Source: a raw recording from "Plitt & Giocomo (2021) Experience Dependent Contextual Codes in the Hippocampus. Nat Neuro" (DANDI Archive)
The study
Head-fixed mice ran virtual linear tracks whose appearance could be blended between two extremes (morph 0 and 1) during two-photon imaging of hippocampal CA1. Groups differed in which blends they saw in training; the study asks how prior experience shapes the way CA1 represents position and context.

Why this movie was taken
It is one of many recordings, not chosen for what it shows. Awake male mouse R1 (CaMKII-cre hemizygous), 'rare morph' group (trained largely on the extremes), runs laps for rewards. Excitatory neurons of the CA1 pyramidal layer express GCaMP6f, brighter as calcium rises when a neuron fires. Left: fluorescence. Right: same field, rise above each pixel's clip median divided by local noise; bright spots are active cells, fine speckle is noise. 140 frames, 0-44.95 s, about 0.32 s apart; each averages 5 raw frames, with 2x2 binning, rigid alignment and smoothing over neighbouring frames, so fast events are blurred. No bleaching correction; scale not recorded; picture may be rotated or mirrored. Lap 45 (morph 1) ends at 1.0 s; lap 46 (morph 0) 2.8-22.2 s; lap 47 (morph 1) 24.6-42.5 s. Rewards 17.3 and 35.8 s; licking 7.1-19.2 and 32.4-38.5 s. Running is slowest around 16-20 and 34-38 s.

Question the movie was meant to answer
Which cells become active, when and where in the field, and does this vary with track position, track version, running or reward?

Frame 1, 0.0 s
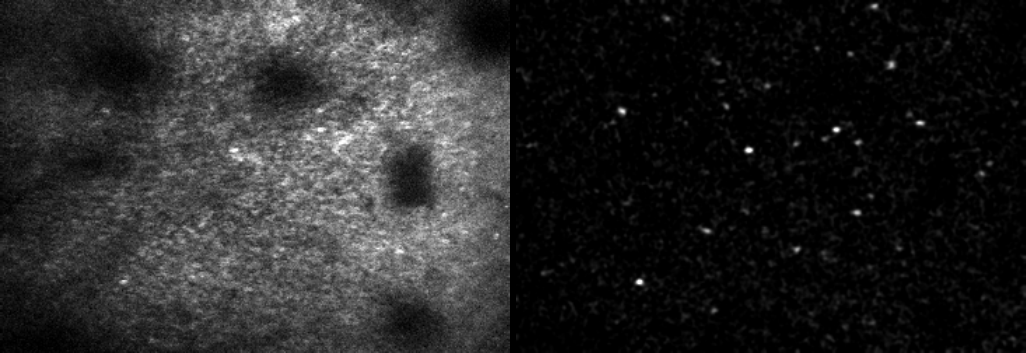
The pyramidal cells of CA1 lie packed in a thin sheet, which the imaging plane cuts through as a dense, grainy field. The dark gaps in it are probably blood vessels or places where they shadow the tissue. CA1 pyramidal cells receive position and context information mainly from CA3 and entorhinal cortex, and inhibition keeps most of them quiet. In other work, many act as place cells, each firing in bursts at a certain track location, and a change of environment can switch which cells fire where (remapping). Spikes open voltage-gated calcium channels, and GCaMP6f reports the resulting calcium rise, which outlasts the spikes by hundreds of milliseconds. The movie lets us ask whether the active set follows position, the morph 0 or morph 1 track, running or reward.

At this moment the mouse is finishing lap 45 on morph 1, and CA1 is in a sparse state: roughly a dozen cells stand clearly above their own baseline, scattered singly among many silent ones. The close-up shows compact, soma-sized signals of unequal strength, as expected if some transients are near peak and others weak or decaying. Neighbours are mostly not active together, which fits the weak anatomical ordering of place fields known in CA1. One frame cannot show whether these cells encode the track's end.

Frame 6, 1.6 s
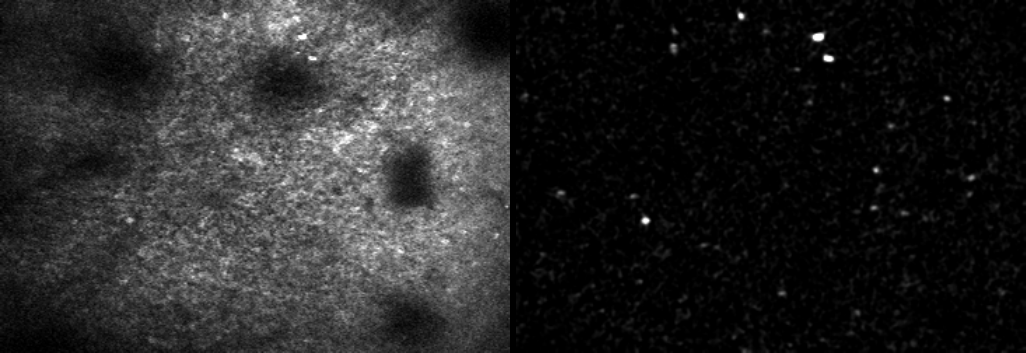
CA1 swaps one small active set for another as the mouse leaves lap 45 and enters the gap between laps. Most cells active at the start hold their signal until about 0.6 s, then fade and are nearly gone by 1.3 s. This suggests that their firing stopped and calcium was cleared, with indicator decay and frame smoothing stretching the fall. Meanwhile, two close neighbours beside a probable vessel shadow rise from faint at 1.0 s to strong by 1.3 s, bright enough to stand out in the raw fluorescence, so each probably fired a burst. Another cell peaks near 1.3 s and is already waning, while a distant one appears at 1.6 s.

The staggered onsets look like a sequence rather than a population-wide burst. The cells may be following the track's end, or the change of scene between laps, but chance firing is possible. Recurrence around 22 and 42 s would support a link to lap end. The pair shows that neighbours can sometimes fire together.

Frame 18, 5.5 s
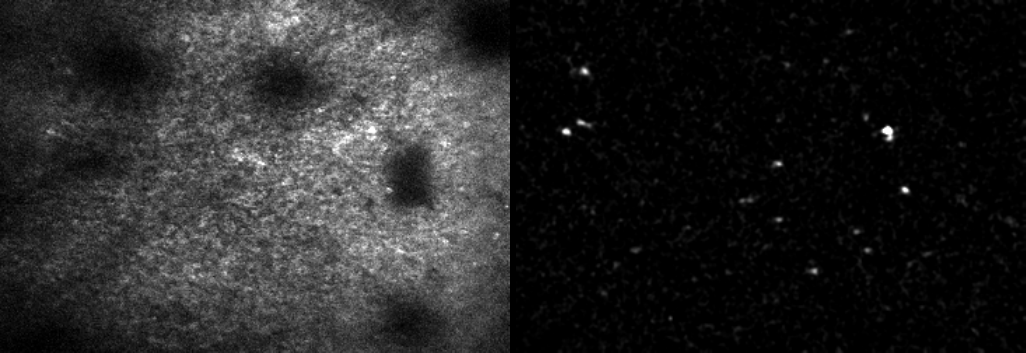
CA1 carries its turnover through the gap and into lap 46 on morph 0, passing through a moment when strong firing nearly stops before a new active set builds. The close pair from the last note has nearly faded by 2.3 s. The distant cell that appeared at 1.6 s is joined by a neighbour, then both weaken and are gone by 3.6 s, less than a second into the lap. At that point only one cell is strong, but about ten weaker ones still stand clear of noise, so the population is not silent. Activity then shifts to new cells: two are active at 4.2 s, one outlasting the other, and both have faded by 5.5 s. One cell brightens steadily from 4.2 to 5.5 s, while two touching cells, or one soma with a process, jump from faint to strong near a probable vessel shadow. A small group also lights up across the field.

Brief, staggered transients fit a mouse moving through successive place fields. The dip in strong signals could reflect weaker bursts or few fields near the start, or chance. Lap 47's start, near 24.6 s, will test whether it recurs and whether these cells prefer morph 0.

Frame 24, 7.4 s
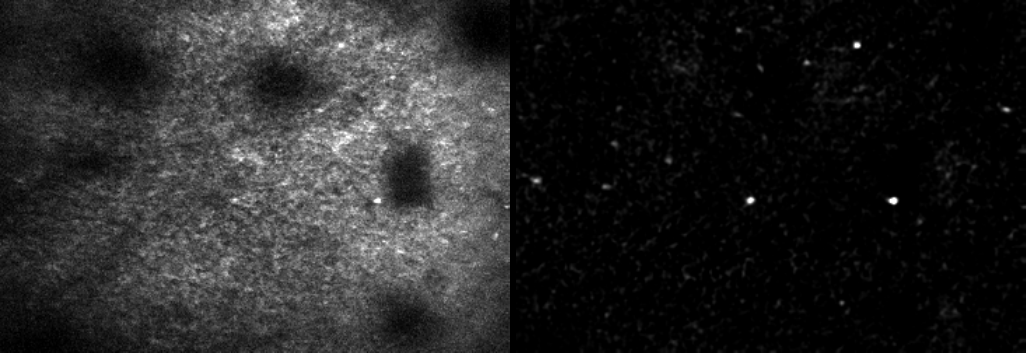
CA1 replaces nearly the whole active set again within about two seconds, one cell handing over to the next as the mouse runs further into lap 46. The group present at 5.5 s fades by about 6.5 s. In the touching pair, the smaller partner is lost first and the larger one lingers, which favours two cells, although a thin process could also clear calcium faster than its soma.

New cells join at staggered times. One builds from 5.8 s, peaks near 6.5-6.8 s and is gone by 7.4 s. Another, far from it, flares at 6.5-6.8 s and then fades. A cell beside the vessel shadow goes from silent to strong by 6.8 s, bright in raw fluorescence, and stays high. Two more rise to 7.4 s.

These overlapping transients fit a place-cell sequence, but one pass cannot prove it. Licking starts at 7.1 s, so the latest cells could follow licking. The vessel-side cell rises slightly earlier, though smoothing blurs onsets.

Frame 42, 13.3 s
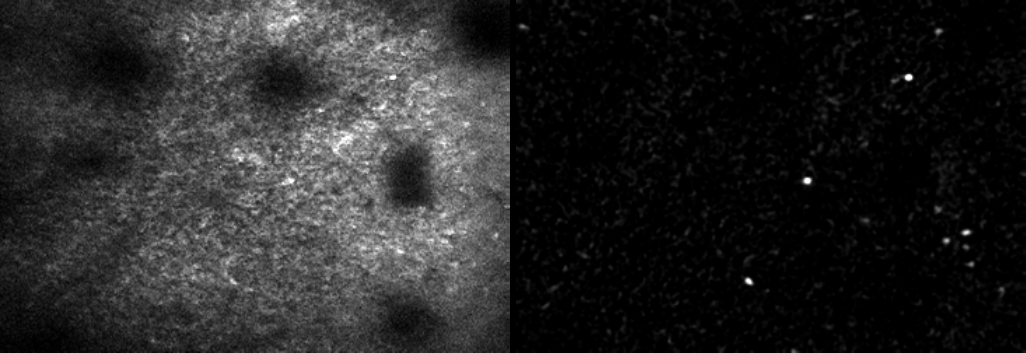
CA1 keeps rotating its active set through mid-lap 46, but in waves rather than at a steady rate. The three strong cells of 7.4 s have faded or nearly so by 8.4 s, leaving one newly bright cell. About ten scattered cells are active at 9.4 s, only three to six mostly weak ones remain from 11.0 to 12.3 s, and three strong cells plus a small cluster stand out at 13.3 s.

The lone cell of 8.4 s dims to about 60% of its peak by 9.7 s, is strong again at 10.3-10.7 s and fades by 11.3-11.6 s. It probably fired two bursts, perhaps within one place field. Another cell beside the same vessel shadow becomes strong at 10.0 s, holds to 11.0 s and is nearly gone by 11.3 s, so local groups share a neighbourhood but not timing.

Licking continues throughout, so licking alone cannot explain this turnover, though a brief response to its onset could. The mid-lap lull suggests that the dip near the lap's start was not special. Position-linked firing remains the likely explanation, awaiting repeated laps.

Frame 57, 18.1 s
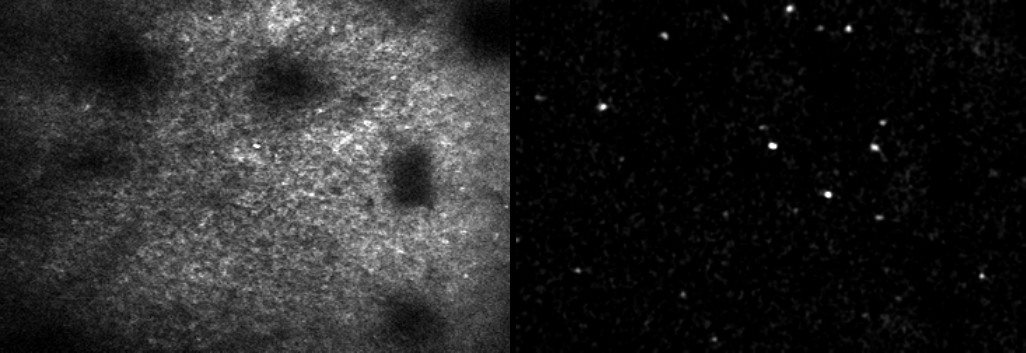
CA1 runs a modest active set as the mouse slows toward reward, then recruits a broader one shortly after it. The three strong cells of 13.3 s are gone by 14.2 s, and overlapping replacements follow. One cell stays active from 14.2 to 15.5 s, and a nearby one takes over from 15.5 to 16.5 s. Two to four strong cells remain between 16.5 and 17.5 s, but by 18.1 s, 0.8 s after reward, about ten scattered cells are clear.

Reward did not start all of this activity. Two cells go from silent or faint at 16.5 s to strong at 16.8 s, half a second before delivery. One has faded by 17.8 s, while the other holds to 18.4 s. Both could reflect location, slowing or anticipation. Most of the others appear after 17.5 s, when the mouse is nearly stationary on the track at about 374 cm, so new track positions cannot explain their recruitment. They could be following reward or consumption, or a place code that covers the stopping point. Slow running can also allow sharp-wave ripples, brief synchronous bursts known from other work, which this frame rate cannot identify. The reward at 35.8 s, on morph 1, offers a comparison.

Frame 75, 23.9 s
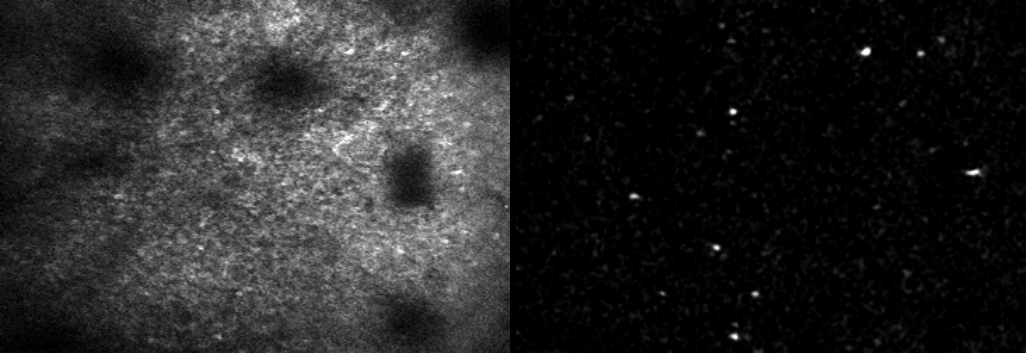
CA1 drops its broad post-reward activity within a second, passes through its sparsest spell so far, then recruits new cells through the end of lap 46 and into the gap. Of ten cells clear at 18.1 s, three remain at 18.8 s and none at 19.1 s, and only three are clear at 19.4-19.7 s. The mouse stays near 374 cm from reward until 20 s, so the set turned over without a matching change of place. Firing tied only to position would have persisted. Licking continues to 19.2 s, so consumption did not sustain the group either. A brief reward response or synchronous event remains possible.

Two cells dominate at 20.0 s, and about four others at 21.0 s as running resumes. Several signals near 22.0 s are stretched sideways, which suggests residual brain motion.

In the gap, some cells from the gap after lap 45 fire again. One member of the 1.3 s pair returns at 22.6-23.0 s, and three cells active near 1.9-2.6 s return together at 23.3-23.9 s, at about the same delay after lap end. Recurrence of the same cells argues against chance firing. Most of the gap set is nevertheless different, as might be expected if the preceding or coming track also matters.

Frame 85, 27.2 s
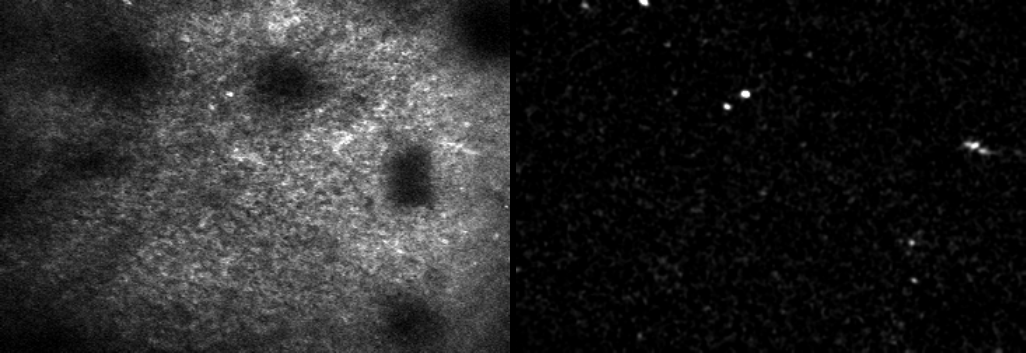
CA1 clears its gap-time set and again loses its strong signals as lap 47 begins on morph 1, then recruits a new group. Most cells active at 23.9 s have faded by 24.6 s, and at 24.9 s no cell is strong, although about eight weak ones stay clear. One cell beside a probable vessel shadow is strong at 25.5 s and gone by 26.2 s, so its firing was probably brief.

Activity then builds again. One cell rises from faint at 26.2 s to clear at 26.5 s, and its close neighbour joins it and outshines it by 27.2 s. An elongated signal also strengthens, visible as a thin streak in raw fluorescence; with other cells still round, it is probably a process or adjoining cells rather than motion.

Strong firing has now dipped just after lap start on both track versions, but weak cells persist and sparser spells occurred mid-lap, so a start-of-lap effect is only weakly supported. The cells themselves differ: of about 32 active over this first stretch of morph 1, only two also fired over the same stretch of morph 0, no more than chance. That is what remapping between the tracks would produce, though one lap of each cannot exclude cells that simply skip laps.

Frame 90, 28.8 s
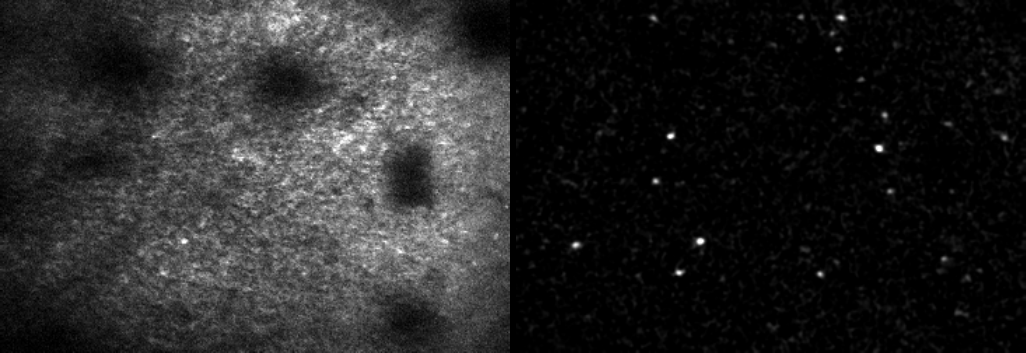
CA1 moves from the lull at the start of the lap into a broader active set as the mouse runs deeper into lap 47. All the strong cells of 27.2 s have faded, and by 28.8 s about eight to ten others are active, scattered across the field. In the close pair, the cell that rose first also fades first. Its partner holds until 27.5 s, and a third neighbour becomes strong at 27.8-28.1 s. This local relay could reflect successive place fields or chance, since distant cells join over the same period.

The elongated signal loses its thin tail first, leaving a compact core that fades by 28.5 s. That favours a soma with a process, which could clear calcium faster.

Another cell rises at 27.5 s, stays strong from 27.8 to 28.5 s, then fades, so turnover takes about a second. The mouse is not licking and reward is still seven seconds away, so neither is needed to drive this turnover. Position on the track remains the likely driver.

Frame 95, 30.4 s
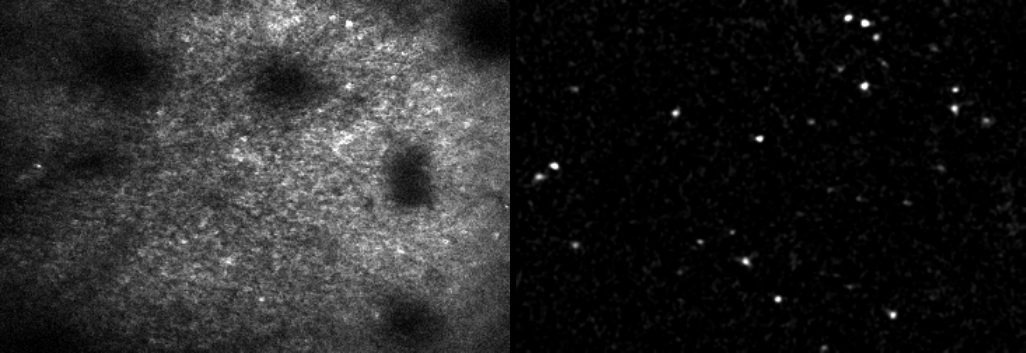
CA1 reaches its broadest active set so far and swaps most of its members: about twenty cells are clear at 29.1-29.4 s and about sixteen at 30.4 s, scattered across the field. The brightest cell of 29.1-29.4 s, obvious in raw fluorescence, was already strong at 28.8 s, holds through 29.8 s and is faint by 30.4 s. A cell near a probable vessel shadow dims sharply by 29.8 s, while another below it is weak at 29.1 s, strong from 29.4 to 30.1 s, then nearly gone. Two close neighbours appear faintly together at 30.1 s and brighten by 30.4 s.

Unequal durations suggest that cells differ in burst length, perhaps because their place fields differ in width, rather than sharing one common pulse. At the far edge, one cell leads its neighbour by over half a second, so adjacency alone does not set timing.

Licking has not begun, so this recruitment does not depend on it. The mouse is crossing about 137-177 cm. Over the same stretch of lap 46 only about six cells were clear at a time, and just one of the 43 cells active here fired there too, no more than chance. Morph 1 therefore seems to have its own, larger set at this place, pending repeated laps.

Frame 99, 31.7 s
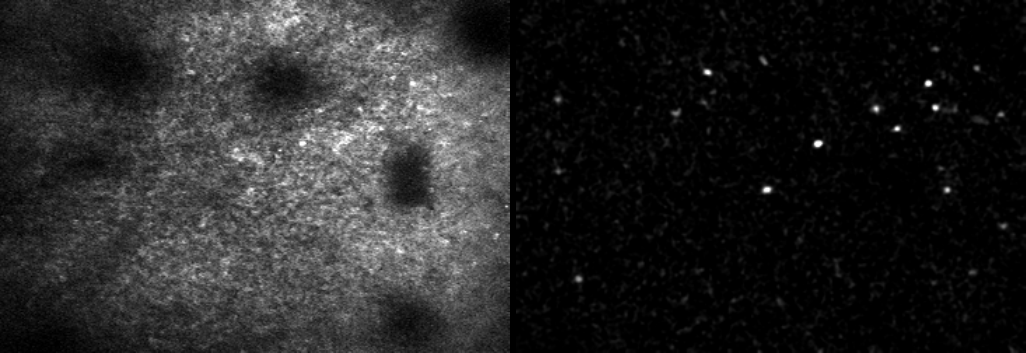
CA1 trades its broad mid-lap set for a new one in just over a second, passing through a thinner phase on the way. Of the dozen or so clear cells at 30.4 s, most have dimmed or gone by 31.0 s, and a fresh set of about eight stands out by 31.7 s.

The close-up shows overlapping handovers. One cell is strong until 30.7 s, two others peak from 30.7 to 31.0-31.4 s, and four more become clear between 31.4 and 31.7 s. Two cells elsewhere go from faint at 31.0 s to very strong at 31.4 s and stay there, so each probably fired a sustained burst.

One cell fades from a compact spot into a diffuse streak while its neighbours stay round. A later-active process or adjoining cell could explain this, so processes need not always clear calcium first.

Licking starts only at 32.4 s, so it cannot trigger this turnover. Successive place fields remain likely, though anticipation of reward could contribute.

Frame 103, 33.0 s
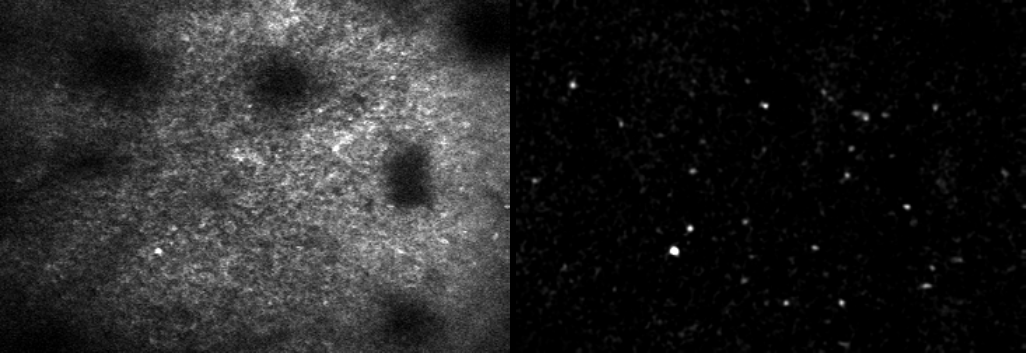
CA1 completes another handover as the mouse begins licking on lap 47, and it does so in overlapping steps rather than with one shared burst. The two cells that were strong from 31.4 s decline from 32.0 s, one ahead of the other, and are weak or gone by 32.3-32.7 s, so their firing probably ended by about 31.7-32.0 s. Several cells, one of them elongated, peak near 32.3 s and weaken by 33.0 s. Two close neighbours then rise from barely visible at 32.3 s to strong at 32.7 s. One keeps brightening and stands out in raw fluorescence at 33.0 s, probably after a stronger or longer burst, while the other levels off.

Beside a probable vessel shadow, one cell stays strong to 32.7 s after its neighbour has faded by 32.3 s, so burst length again differs locally.

Licking starts at 32.4 s, when this turnover is already under way. The late pair could follow licking, but frame smoothing blurs which came first. Track position or reward anticipation could also explain it.

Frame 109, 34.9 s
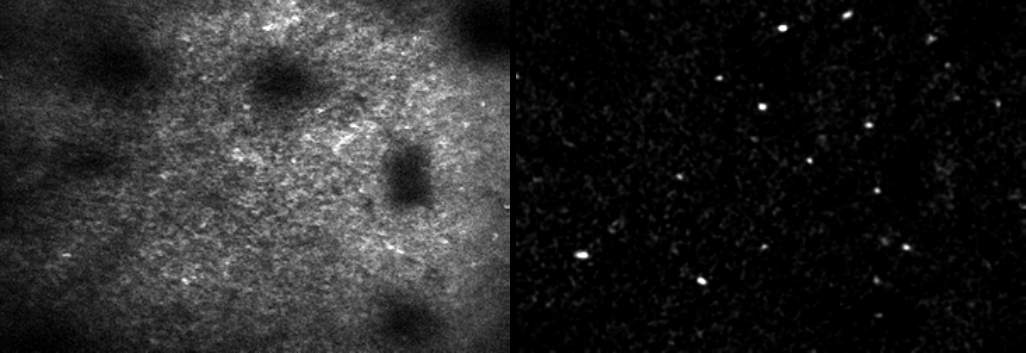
CA1 stays broadly active as the mouse licks and slows toward reward on lap 47, and several cells now hold their signal for longer. One cell beside a probable vessel shadow jumps from weak at 33.3 s to strong at 33.6 s and is still clear at 34.9 s. In a touching pair, the first cell is strong at 33.3 s and its neighbour at 33.6 s; the first fades by 34.0 s while the second persists to 34.9 s. Slower running would lengthen the crossing of a place field, which could explain these long signals, though stronger bursts could too. Tissue sharpness dips a little from 33.3 to 35.2 s, so slight brain displacement may also bring some cells into view or change their strength.

Turnover continues around them. The brightest cell of 33.0 s holds until 34.0 s and is nearly gone by 34.6 s, long after its partner. Two distant cells become strong between 34.3 and 34.9 s.

About sixteen cells remain clear, whereas lap 46 had about six at a time over the same stretch of track, so slowing and licking need not thin the active set. Four of the 41 cells active here also fired there on lap 46, as chance predicts. Reward comes only at 35.8 s, so its delivery cannot explain this recruitment.

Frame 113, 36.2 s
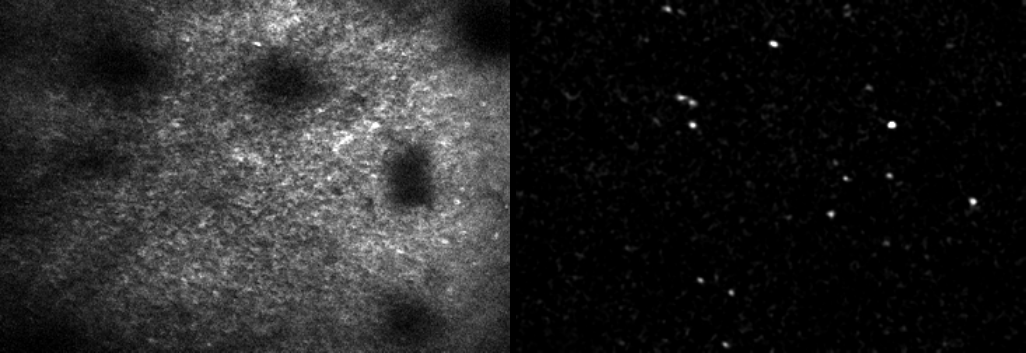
CA1 lets its approach-to-reward set fade around reward delivery and replaces it with a new scattered group within about 0.4 s. Most cells active at 34.9 s are weak or gone by 35.9 s, when only about two are strong. Beside the vessel shadow, one cell dims as its neighbour appears at 35.2 s, reaches full strength by 35.6 s and is still strong at 36.2 s. A second cell also rises from 35.2 s, and is already fading at 36.2 s. Both began before the 35.8 s reward, so delivery did not start them; location, slowing or anticipation could.

The newer group differs: one cell jumps from barely visible at 35.9 s to strong at 36.2 s, clear in raw fluorescence, while three close neighbours and a distant cell brighten from faint traces. This is a swap rather than a broadening, since the number of clear cells falls from about 17 at 35.3 s to 13 at both 35.9 and 36.2 s. None of the roughly eighteen cells active here just after reward was active in the two seconds after lap 46's reward. The two rewards came at different places (374 and 318 cm) and on different tracks, so the groups look tied to place or context rather than to reward alone, though rare reward cells could be missed.

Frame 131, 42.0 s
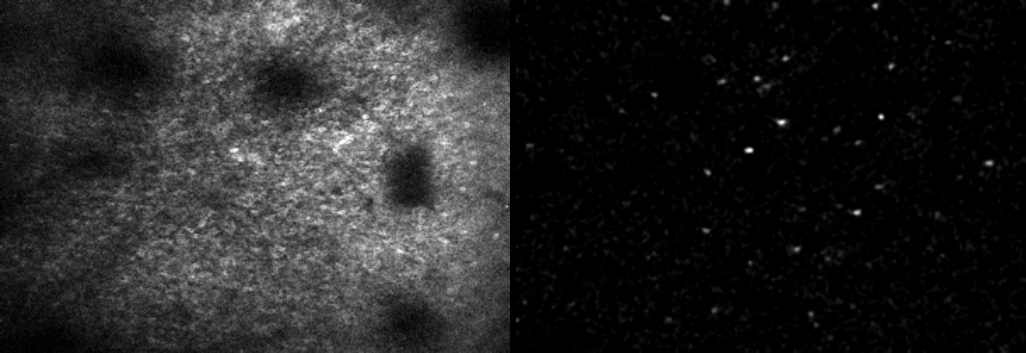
CA1 holds part of its post-reward set for about three seconds, then returns to rapid turnover as the mouse runs on toward the end of lap 47. Two strong cells of 36.2 s are strong again at 38.2 s. One stays bright throughout, while the other dims by half to 37.5 s and recovers, so it probably fired again, although slight focal drift could contribute. The mouse stands at about 318 cm until 38 s, so cells with fields there would keep firing; consumption or a reward-related state could also sustain them. Lap 46's group vanished within a second although that mouse, too, barely moved, so standing still does not fix the active set.

From 38.2 to 39.5 s a cell at the tissue edge brightens along branching processes, peaking at 38.5 s. It is probably one neuron whose soma and nearby dendrites lie in the plane, which suggests a strong burst.

By 40.1 s nearly all of the fresh 39.1 s group is quiet. Recruitment peaks again at 41.4 s and stays scattered to 42.0 s. About half of the cells active near 41.3-42.1 s, nine of nineteen, are cells that fired as lap 45 ended, also on morph 1, against about one expected by chance. CA1 is therefore returning to the same pattern at the same place on the same track.

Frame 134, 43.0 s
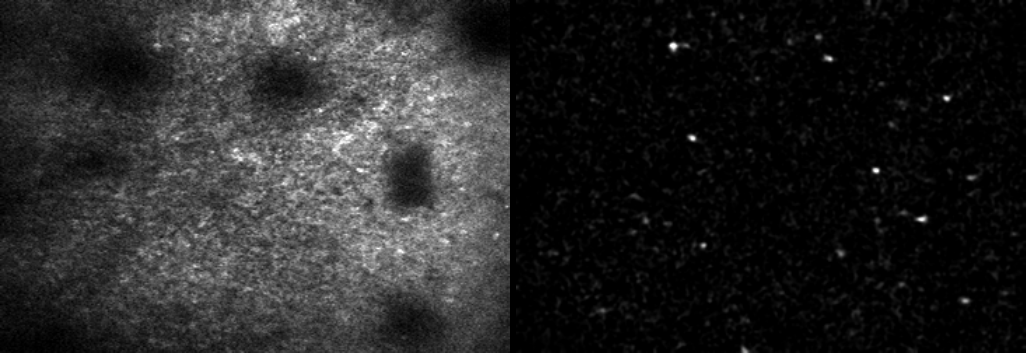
CA1 replaces almost its whole active set as the mouse crosses from lap 47 into the gap, and much of the replacement repeats what it did after lap 45. The two strongest cells of 42.0 s part ways: one is gone by 42.4 s, while its neighbour, a cell that also fired as lap 45 ended, stays strong, fades at 42.7 s and is nearly lost by 43.0 s. A small cluster nearby declines over the same period.

New cells join in steps. Two rise from faint at 42.4 s to strong at 42.7 s and stay strong. By 43.0 s, five others are clear or strong, including one beside a probable vessel shadow that is bright in raw fluorescence after a probable burst.

Four of the eleven cells clear just after lap end had fired in the gap after lap 45, where chance would give fewer than one. They include the cell that peaked near 1.3 s and, more weakly, one member of the close pair of that moment; the other member returned after lap 46 instead. The pair is therefore not a fixed unit, but its cells are tied to this phase of the task. The repeat after both morph 1 laps favours a response to track end, the scene change or distance run over chance firing.

